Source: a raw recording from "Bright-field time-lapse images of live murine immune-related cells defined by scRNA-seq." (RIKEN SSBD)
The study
The depositors filmed single live mouse cells in bright field (Nikon Ti2-E, 20x objective), then isolated each with an automated cell picker and profiled it by single-cell RNA sequencing, which gave its type. One set covers three cell lines (T cell, leukemia, hematopoietic progenitor); the other covers primary peripheral blood mononuclear cells (CD4+ T, CD8+ T and B cells).

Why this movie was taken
It is one of many recordings in the blood-cell set, linking a live cell's appearance to its sequenced type; it was not chosen for any event. It shows one cell typed as CD8+ T. There is no fluorescent marker: grey levels are optical contrast and depend on focus. One focal plane, 30 frames, 1 min apart, 0 to 29 min. The field is a 32 x 32 µm crop, enlarged 4x from 100 x 100 pixels (0.08 µm per pixel as shown), so fine detail is limited. Contrast is fixed; no frames were dropped or averaged. The crop appears re-centred on the cell in each frame (inferred), so travel across the dish cannot be read. No treatment or stimulus is recorded; medium, temperature and substrate are unknown.

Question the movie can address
What do the cell's outline, size, shape and internal texture look like over 29 min, and do they change?

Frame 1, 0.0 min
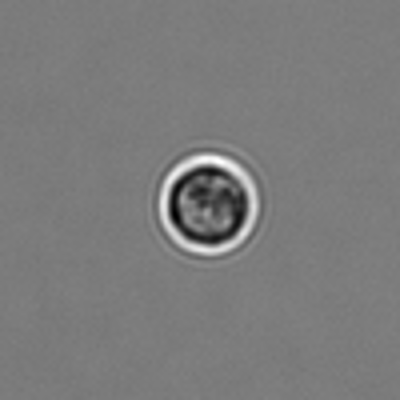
The cell is a CD8+ T lymphocyte from mouse blood, identified by sequencing after filming, and it begins round, smooth and apparently unpolarised. Its dark margin measures about 6 to 7 µm across, allowing for uncertainty in placing the membrane within the bright and dark optical rings. That is the size expected of a small, resting lymphocyte; an activated blast would usually be larger.

In such cells a nucleus of mostly compacted chromatin fills most of the volume, leaving a thin shell of cytoplasm with a few mitochondria. A contractile actin cortex, linked to the membrane by ERM proteins and studded with short microvilli, keeps a suspended cell spherical. Chemokine, adhesion or antigen signals can loosen that cortex locally, so that the cell extends a leading edge and draws a uropod behind it.

No front, uropod, bleb or spreading is visible here, so cortical tension is probably balanced around the cell and adhesion weak. The mottled interior probably combines chromatin clumps with overlying organelles, though focus affects this pattern and the nuclear border cannot be resolved. The sharp, intact outline gives no sign of lysis, but does not prove health. With no stimulus recorded, the movie asks whether this state holds for 29 min.

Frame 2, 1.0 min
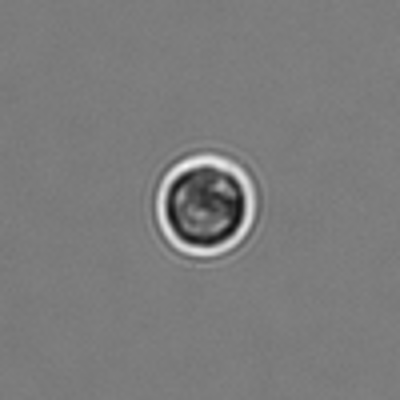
The T cell keeps its size and nearly round outline over this minute, and its interior keeps much of its arrangement too, so the cell is holding its state and has probably only turned slightly. Dark material still runs from the centre toward one side with paler cytoplasm or chromatin around it, and a turn of about 12° in the focal plane brings the two patterns into close agreement.

A small whole-cell rotation of a weakly attached lymphocyte would do this; rotation of the nucleus inside a stationary cell could look the same, and one-minute sampling cannot separate them. A pale patch near the margin has become more distinct and the dark clumps have softened, so a slight tilt or focus shift probably accompanied the turn, although the rings around the cell are similar.

The margin is slightly flattened beside the pale patch, and its dark edge is weaker nearby. This could be a local cortical ruffle or shallow fold, but one frame is not enough to call it a protrusion or the start of a front.

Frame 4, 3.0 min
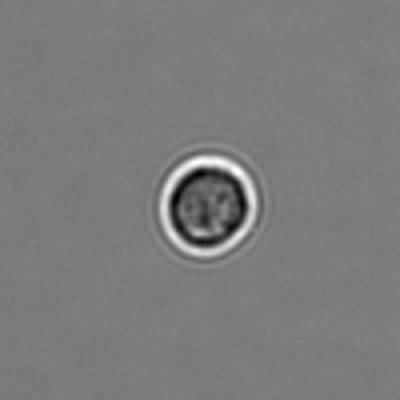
The T cell's surface is being deformed locally while the cell as a whole stays compact and unpolarised. The shallow flattening seen at 1 min has gone. At 2 min the margin instead makes a small angular bump on one flank, well under a micrometre high. By 3 min that bump has softened to a blunt corner beside a flatter stretch of edge, leaving the outline slightly oval. Features this brief argue against a front being established, which would be expected to persist and enlarge.

Small imbalances in cortical actin and myosin tension, or a ruffle or cluster of microvilli, could produce them. A fixed irregularity carried around as the cell turns would look similar.

Unlike the first minute, the interior no longer carries over clearly: the pale patch disappears, and by 3 min a short dark streak and a separate dark spot stand out. The cell may have rolled or tilted out of its earlier plane, but no clump can be followed from frame to frame, so internal movement or slight refocusing remains possible.

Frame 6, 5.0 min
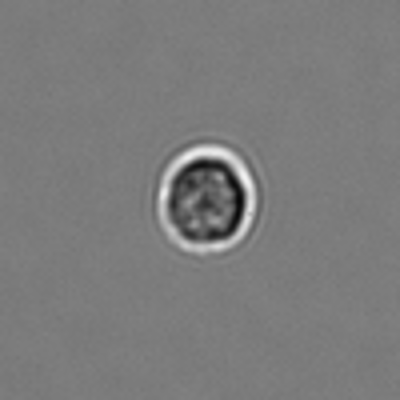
The T cell is now departing a little further from a sphere, lengthening slightly along one axis while its cortex becomes uneven. Its dark margin measures about 6.1 by 6.7 µm at 5 min, against roughly 6.0 by 6.4 µm at 3 min. The difference is near the limit of measurement, so it suggests a shape change rather than growth. The corner seen at 3 min is gone. At 4 min the dark edge fades along a different flank, and by 5 min the outline has flattened facets and small irregularities there, at one end of the long axis.

The interior carries over at 4 and 5 min, with a dark patch near the margin and another near the centre in similar places after a turn of only about 12°. If they are the same structures, the cell turned little in that minute, which makes active cortical remodelling more likely than rolling alone. Local actin ruffling or uneven myosin tension could do this, though a tilt or focus shift could also weaken the edge. No front or uropod has formed.

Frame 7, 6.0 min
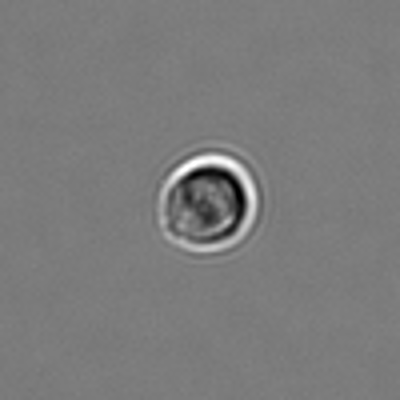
The T cell has become asymmetric. The flank whose edge already faded at 4 min and was irregular at 5 min is now a low, broad bulge with a thin, weak margin and paler contents, meeting the rest of the margin at a small notch, while the opposite side keeps a smooth, strongly dark contour. The elongation seen at 5 min has not grown. The long axis, still about 6.5 to 7 µm, now points obliquely toward the bulge, so the cell has changed shape without clear enlargement.

Two dark patches, one off-centre and one central, lie roughly where they did at 5 min but now nearly join in a band, which argues against a large roll. Probably the cortex weakened on that flank over about two minutes and cytoplasm has moved in beside the nucleus. The bulge could be a broad bleb or an early front, and its persistence would help tell them apart. A tilt exposing a thinner side remains possible. A pale arc inside the opposite margin might trace the nuclear border or a surface fold, but could equally be an optical ring.

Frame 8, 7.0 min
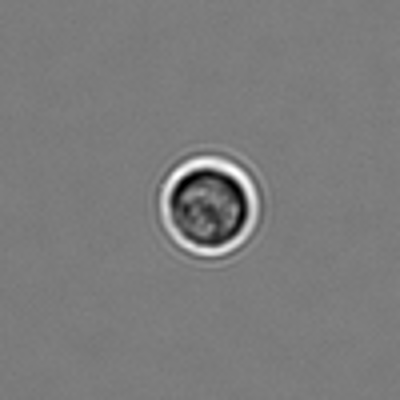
The T cell has rounded up again, losing the broad bulge within a minute. Its margin is nearly circular, about 6.2 µm across, and a dark edge has returned around most of the former bulge, although that side is still the weakest. This loss counts against a front being established. A transient bleb or ruffle fits better: in blebbing cells, actin reassembles beneath the bleb's membrane and the cortex is drawn back over about 1 to 2 min, probably by myosin [PMC4632591]. Cortical tension has probably evened out here in a similar way, though a tilt could have carried the bulge out of focus.

A slight flattening and small kink remain on the flank that carried the notch, so recovery may be incomplete. Inside, the spot near the margin and the central patch match the pair seen at 6 min after a turn of about 35° in the focal plane, so the cell, or its nucleus, has rotated modestly. A turn in that plane would have carried the bulge around, not removed it, so the outline itself has probably been remodelled. The pale arc has gone, which weakens its reading as a lasting nuclear border.

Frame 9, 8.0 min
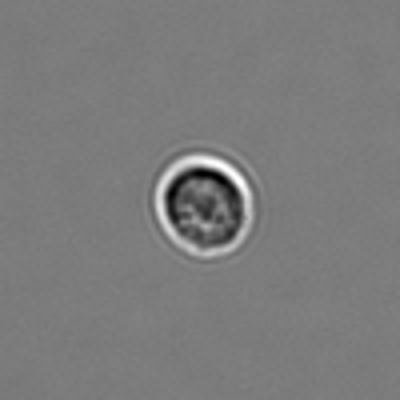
The T cell's return to a rounder shape did not last: it has lengthened again, and the cortex is irregular near the flank that kept a kink at 7 min. Its dark margin is now about 6 by 6.8 µm, against a nearly circular 6.2 µm, with two flattened sides along an oblique axis. The end near the kink has a thinner, weaker edge and a small angular indentation, while the opposite end stays smooth and strongly dark.

A central dark patch and a spot toward one side lie roughly where they did at 7 min, which argues against a large roll. Repeated deformation in one region would fit a locally weak or actively ruffling cortex, where myosin tension and membrane attachment keep changing. The evening-out of tension I suggested at 7 min was therefore brief at best. A modest tilt could still thin the edge on that side. No protrusion extends beyond the rounded body, so this is not yet a front.

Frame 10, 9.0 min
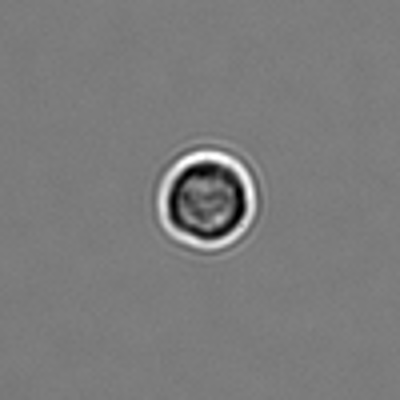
The T cell has rounded up a second time, its long axis shortening from about 6.8 to 6.3 µm while its width increases from about 6.0 to 6.2 µm, so contents have been redistributed. The flank that looked thin and weak at 8 min again has a strong dark edge. Short swings between oval and round, with no lasting front, suggest that the cortex repeatedly yields and is pulled back, probably by actin regrowth and myosin tension.

Recovery is incomplete: a shallow dent remains close to the 8 min indentation, on the flank that also carried the kink at 7 min. This supports a locally different patch of cortex or a small membrane fold, more than scattered ruffling.

The dark margin has thickened all around and the fine spots have given way to a softer, curved central band. A rounder, taller cell could produce this, but so could a focus shift, so I would not infer chromatin or organelle rearrangement, and the strengthened edge alone does not prove a stiffer cortex.

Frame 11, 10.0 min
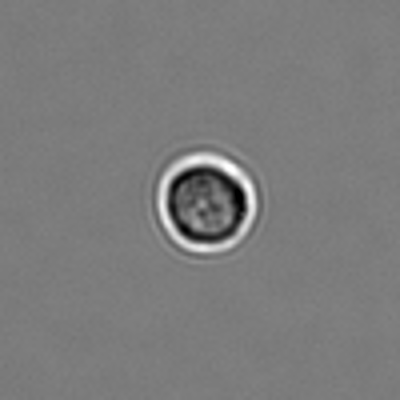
The T cell stays compact, about 6.1 by 6.6 µm, but the irregular part of its cortex is no longer where it was. The dent seen at 9 min has smoothed out, and the almost opposite flank now has a flattened, slightly concave stretch ending at a blunt shoulder with a thick dark edge. This weakens my 9 min suggestion of one distinctive patch of cortex: small, short-lived imbalances in actin and myosin tension at different sites would explain it as well. A fixed fold carried around by a large roll remains possible, since the interior cannot be matched securely between frames.

The soft central band has given way to separate dark spots around a small pale centre, while the dark margin stays about as thick as at 9 min. The focus or cell height may therefore have changed little, and a turn or tilt of the cell, or movement of organelles, could bring these spots into view. They do not by themselves show rebuilding of chromatin. The shoulder does not project as a front.

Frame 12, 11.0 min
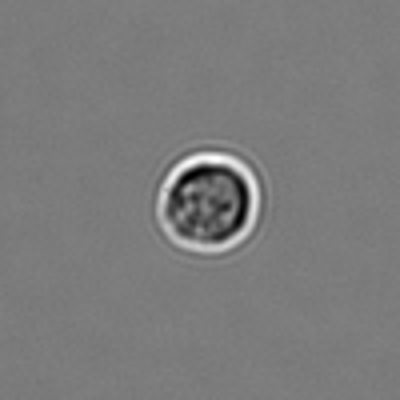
The T cell has become lopsided again, swapping the shoulder seen at 10 min for a broad, weak-edged flank on roughly the opposite side. The former shoulder is now a smooth, strongly dark curve. The outline is slightly oval, about 6.1 by 6.7 µm, with its long axis toward the weak flank, so this is a modest change of shape rather than clear growth.

The weak flank faces the same way in the field as the bulge at 6 min and the indentation at 8 and 9 min. Probably the cortex has again locally slackened or ruffled there, letting cytoplasm spread beneath it, and the repeated site revives the idea of a weak patch. However, the interior has turned since 6 min, so I cannot show that it is the same piece of cortex, and a tilt or uneven lighting could favour one side. Without a distinct extension beyond the rounded body, the asymmetry does not establish a leading front.

Several dark patches separated by pale spots now stand out, mostly toward the weak flank. They may be organelles or chromatin brought into view by tilt or focus, and none can be matched securely to 10 min. A faint nick where the strong and weak edges meet could mark a small fold, but needs to recur.

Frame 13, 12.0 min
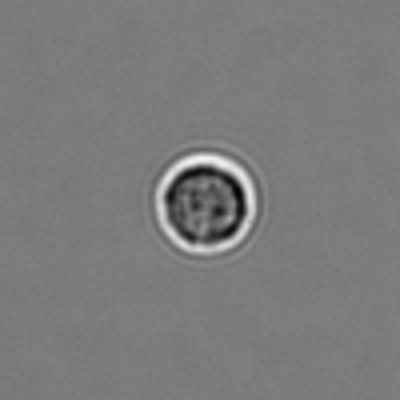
The T cell has rounded up for a third time, drawing in the broad flank it carried at 11 min. Its outline is again nearly circular, about 6.3 µm across instead of 6.1 by 6.7 µm, and a dark edge has returned along most of the weak side. As after the bulge at 6 min, loss within a minute fits a transient bleb or cortical ruffle, pulled back probably by actin regrowth and myosin tension, better than an early front. The edge on that side remains somewhat thin and slightly flattened, so recovery is incomplete.

Because the weaker edge still faces the same way as at 11 min, a large turn in the focal plane is less likely. The interior gives no such help: a dark patch off-centre and a second near the centre stand out, but they do not match the patches of 11 min securely, so tilt, refocusing or organelle movement may have intervened. The nick I noted at 11 min has gone, and a similar speck lies almost opposite, in the optical ring outside the cell, so neither supports a membrane fold.

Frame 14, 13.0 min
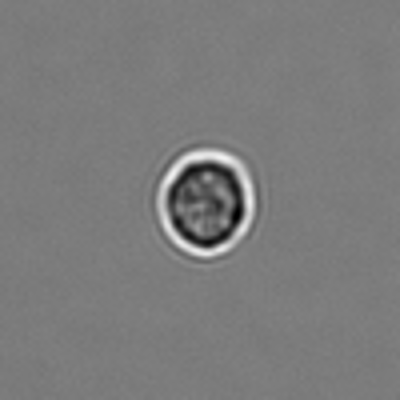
The T cell has lengthened again, this time without a weak-edged bulge. Its outline goes from nearly circular, about 6.3 µm across, to roughly 6.0 by 6.8 µm, narrowing in one direction as it lengthens in the other. That favours redistribution of contents over growth, though cell height is unseen. Unlike the bulges at 6 and 11 min, the dark edge is strong nearly all round, and the flanks are flattened into shallow facets that meet in a blunt taper at one end, close to the thin edge seen at 12 min.

This looks less like a local bleb than uneven actomyosin tension across the whole cortex, probably squeezing the sides more than the ends. The interior pattern of 12 min does not carry over clearly, so a tilt showing an already oval cell from another side remains a serious alternative. The blunt end could be early polarisation, but it lacks a distinct extension and would need to persist.

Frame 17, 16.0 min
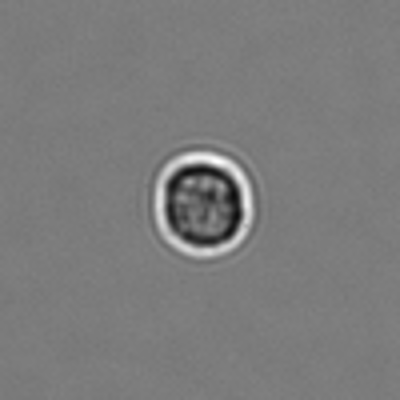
The T cell keeps remodelling its outline without settling into a polarised shape. The blunt taper of 13 min has flattened by 14 min, when the cell measures about 6.3 by 6.7 µm and its edge is weaker beside the former tip. At 15 min a corner returns at nearly the same end, another appears on an adjacent flank, and straight facets link them. By 16 min both are gone, leaving a smooth, slightly boxy but clearly longer oval, about 6.2 by 6.9 µm. The taper was therefore not the start of stable polarity.

The outline at 15 min is broad, about 6.5 by 6.7 µm, but encloses almost the same area as the longer oval at 16 min, so contents have mainly been redistributed. Straight facets between corners suggest a cortex under uneven actomyosin tension more than a rounded bleb.

The interior pattern carries over through this interval, turning in the focal plane by about 25° one way, back again by 15 min, then about 40° by 16 min. The cell, or its nucleus, is probably rocking. A simple turn of that kind would carry the corners around intact, so their loss suggests real remodelling, although tilt can contribute.

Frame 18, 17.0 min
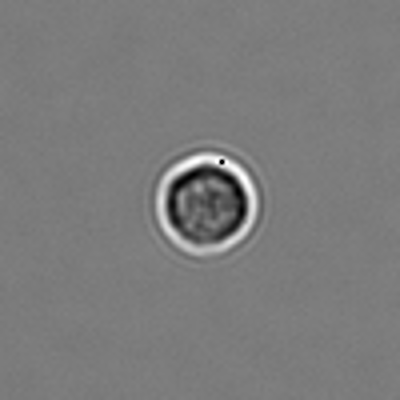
The T cell has rounded up again, but its cortex is now faceted. The dark margin goes from about 6.2 by 6.9 µm to nearly equal axes of 6.3 to 6.6 µm, shortening along its former length, with no sign of growth. A straight stretch of edge joins two blunt corners on one flank, and the opposite flank is slightly flattened. The actomyosin cortex is probably pulling unevenly over short stretches while keeping the whole cell compact. Neither corner extends as a front.

The central dark patch with a streak beside it, and a pale spot nearer the margin, roughly match features at 16 min after a turn of about 30°, which argues against a large roll. A small tilt or focus shift could still explain the softer texture and the weaker edge at one end.

The sharp black dot in the bright ring is about one camera pixel wide and probably a pixel-value error, not a granule or attached particle.

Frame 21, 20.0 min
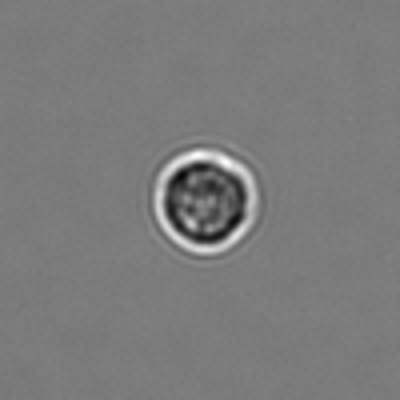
The T cell stays compact while small dents and thickened spots come and go around its cortex. By 18 min the facets of 17 min have mostly relaxed into a smooth outline with one faint flattening. By 19 min that flank is evenly curved, while a neighbouring flank is slightly indented and two dark beads mark the margin roughly opposite. At 20 min a shallow dent lies near the site of the 18 min flattening, and another flank is straightened. The outline measures about 6.4 to 6.7 µm across, so there is no clear growth or spreading.

The beads and dents could be small membrane folds, ruffles or microvillus clusters over a cortex whose actomyosin tension varies locally. Their brief, scattered appearance gives no sign of a lasting front. The interior cannot be matched securely between these minutes, so rolling or tilting could have carried fixed irregularities into view; refocusing may add to the sharper spots at 20 min. The black dot vanished by 18 min, consistent with a pixel error.

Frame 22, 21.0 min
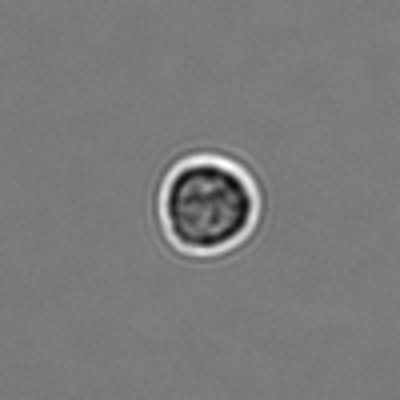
The T cell stays compact, about 6.5 by 6.6 µm, while its cortex shifts from a local dent toward a blunt corner. The dent seen at 20 min has opened into a nearly straight, strongly dark edge. The flank straightened at 20 min remains straight, and the two now meet in a low corner. A faint new notch lies roughly opposite. As at 15 min, straight edges meeting at a corner suggest uneven actomyosin tension more than a bleb pushed out by pressure. The corner does not extend beyond the compact body, so it is not yet a front.

The scattered spots of 20 min have given way to a wavy dark band across the cell with a short streak beside it. I cannot match the two patterns, so the cell probably tilted or rolled, although organelle movement or refocusing could contribute. A roll could also have brought a fixed notch into view, but the persistent straight flank is more easily explained if the cell turned only modestly.

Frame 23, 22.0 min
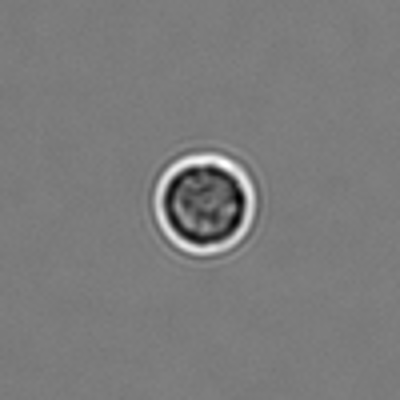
The T cell has relaxed the corner it held at 21 min and is nearly circular again, about 6.4 µm across, so it has redistributed its shape with no clear growth. Both straight flanks that met at that corner now curve, and the notch opposite them has gone. Like the earlier facets, the corner was a brief imbalance in cortical tension, not the start of a front; actomyosin pull has probably evened out over those stretches.

The cortex is still not smooth. A narrow new notch interrupts the dark margin near one end of the formerly straight flank, with a fainter nick further along it. These could be small membrane folds left as that flank relaxed, or gaps between ruffles.

Inside, the wavy band is replaced by a thin arc and a broader dark patch, and the pattern no longer matches that of 21 min at any modest turn. The cell may have rolled or tilted out of its earlier plane, carrying surface features with it; refocusing or organelle movement could contribute.

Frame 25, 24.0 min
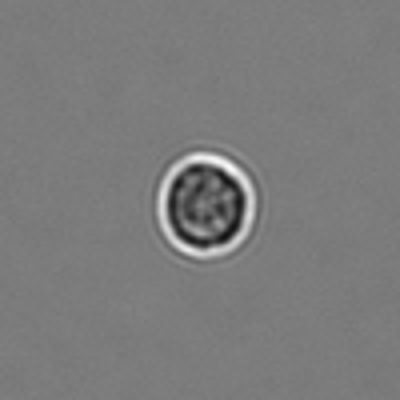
The T cell has lengthened again after staying nearly round through 23 min. Its outline goes from about 6.3 µm across to roughly 6.2 by 6.8 µm at 24 min, a change in proportions that need not mean growth. The activity centres on the flank that carried the notches at 22 min. By 23 min those notches have smoothed out and the dark edge there is thin, but the flank does not bulge. By 24 min the edge is strong again and flattened to slightly concave, ending in a low corner.

This flank has probably been irregular since about 20 min, which suggests a patch of cortex whose actin and myosin tension keeps changing, perhaps slackening and then tightening. A tilt could also thin the edge and expose an already oval profile, and the interior pattern of 23 min does not carry over securely to 24 min, so it cannot exclude a roll. A small nick opposite the flattened flank could be a membrane fold. There is still no front.

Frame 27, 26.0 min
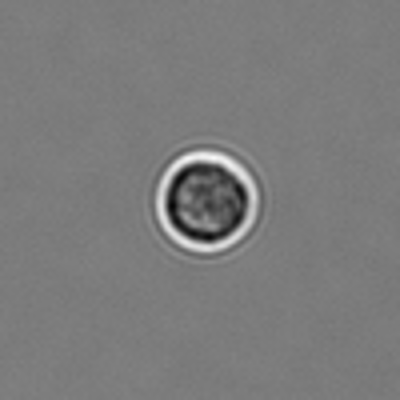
The T cell holds its oval for another minute, then rounds up, while the flank flattened at 24 min stays irregular. At 25 min it still measures about 6.2 by 6.8 µm, with straighter, nearly parallel sides. By 26 min it is about 6.5 µm across both ways, shortening along one axis as it widens along the other, which again fits redistribution without clear growth.

The flattened flank is less distinct at 25 min but returns at 26 min as a slightly concave stretch ending in a low corner, close to its 24 min site. This recurrence strengthens the case for a patch of cortex with locally uneven actomyosin tension, or a persistent membrane fold. The nick opposite has gone, so it was short-lived or turned out of view.

The distinct central spot at 25 min gives way to softer patches and a thicker dark margin. Tilt, a change in cell height or refocusing could explain this, so it does not show chromatin rearrangement. The corner has not extended into a front.

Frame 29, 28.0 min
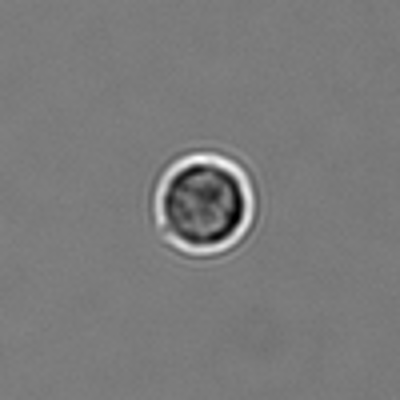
The T cell lengthens and rounds up once more, then shows a small new feature at its surface. At 27 min it has lengthened to roughly 6.1 by 6.8 µm, with a somewhat thinner edge and pale spots among dark patches at one end. By 28 min it is nearly circular, about 6.4 µm across, and that end has a strong dark edge again. The lengthening is symmetrical and its edge is not nearly as faint as in the bulges at 6 and 11 min, so uneven cortical tension fits better than a bleb, though tilt could contribute. Its loss within a minute again argues against a front. The concave stretch and corner of 26 min have smoothed out by 27 min, so that irregularity was not fixed.

At 28 min a speck just under 1 µm wide interrupts the bright ring, away from the former thin end, and the margin beneath it is weak. It spans several camera pixels, so a single-pixel error is unlikely. It could be a fine membrane projection, a shed vesicle or an attached particle; one frame cannot decide.

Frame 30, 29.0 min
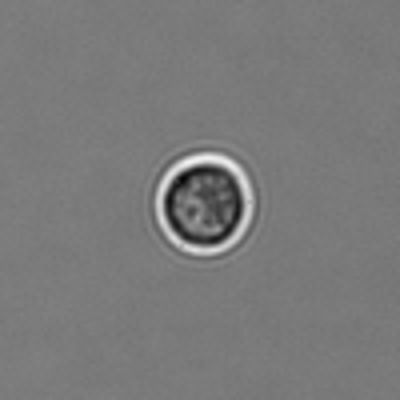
The T cell ends the movie compact and unpolarised, with a more even edge than a minute ago. Its thin-edged flank has regained a dark margin. The outline is about 6.3 by 6.6 µm, so any lengthening is close to measurement error. Probably cortical tension has evened out again, though focus or cell height could thicken the margin too.

The speck of 28 min is gone from its site. Two fainter marks interrupt the bright ring elsewhere, one about 30° further round, but both are near one camera pixel wide and may be pixel errors. The interior pattern does not match that of 28 min securely, so the speck may have detached, retracted, left focus or been carried out of view by a roll.

Over 29 min, the cell repeatedly changed shape without a front, a uropod or marked spreading. Its projected diameter averages about 0.15 µm more from 11 min onward than before, which slight settling or a focus drift could explain. All this fits a small, weakly adherent lymphocyte with an active cortex, but these images cannot fully separate remodelling from tilting or prove quiescence.

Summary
This small CD8+ T cell stays compact for 29 min while its surface is repeatedly deformed and restored. In resting lymphocytes generally, active ERM proteins tie the membrane to the actin cortex and help keep the cell symmetrical; chemoattractants break that symmetry through ERM dephosphorylation [PMC7073024]. Here the cell starts nearly round (0 min). It forms weak-edged bulges at 6 and 11 min, each drawn in a minute later. It also becomes oval without a clear bulge, as at 8, 13, 16, 24 to 25 and 27 min, and takes on straight facets and corners at 15, 17 and 21 min. It ends compact at 29 min.

Cortical patches probably slacken or bleb and are pulled back by actin regrowth and myosin tension. Tilting of a weakly adherent cell could produce some of these profiles. No front or uropod appears, although two other CD8+ cells filmed in the same set do polarise. This fits a resting cell but does not prove quiescence.

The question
Partly answered. The outline is clear: nearly round at 0, 7, 12 and 29 min, oval at 8, 13 and 25 min, and cornered at 21 min. Shape therefore changes, but briefly and reversibly. The long axis is at most 1.15 times the short one, against 1.10 in a quiet, round B cell of the same set, so only the strongest ovals (8, 13, 25 and 27 min) stand out. The cell stays about 6 to 7 µm across. Its mean diameter rises slightly, from 6.35 µm up to 10 min to 6.50 µm from 11 min, half a camera pixel. This could be slight flattening or focus drift; volume is unknown because height is unseen.

The internal texture also changes, but in several intervals the same pattern persists and turns (0 to 1, 4 to 7 and 13 to 17 min). Elsewhere rolling, refocusing and true internal movement cannot be separated, and the nuclear border is unresolved.

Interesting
1. The cell bulges and recovers within about a minute (6 to 7 and 11 to 12 min). This could be blebbing or ruffling in an otherwise resting cell; bleb retraction takes 1 to 2 min in other cells [PMC4632591]. I am moderately confident in the shape changes, less in their cause. Faster three-dimensional imaging of membrane and F-actin, with and without myosin inhibition, would test it.

2. Irregularity clusters by side. The weakest edge faces roughly the same way from 4 to 19 min, including both bulges, and another flank is irregular from about 20 to 26 min. These may be weak cortical patches, but a B cell in the same set also shows one persistently weaker side, so tilt or uneven lighting could contribute. My confidence is low. Labelled ezrin or moesin and myosin, with a surface landmark to track rotation, could decide.

3. The interior pattern turns by about 10 to 40° between some frames, clearest at 0 to 1, 6 to 7 and 15 to 16 min, and back and forth from 13 to 16 min. At 6 to 7 min the bulge vanishes and at 15 to 16 min the corners vanish, and neither is simply carried around. The cell may rock, or its nucleus may rotate inside it. My confidence is moderate for the turns, low for which part turns. A DNA dye and membrane-bound beads imaged in z-stacks would separate the two.

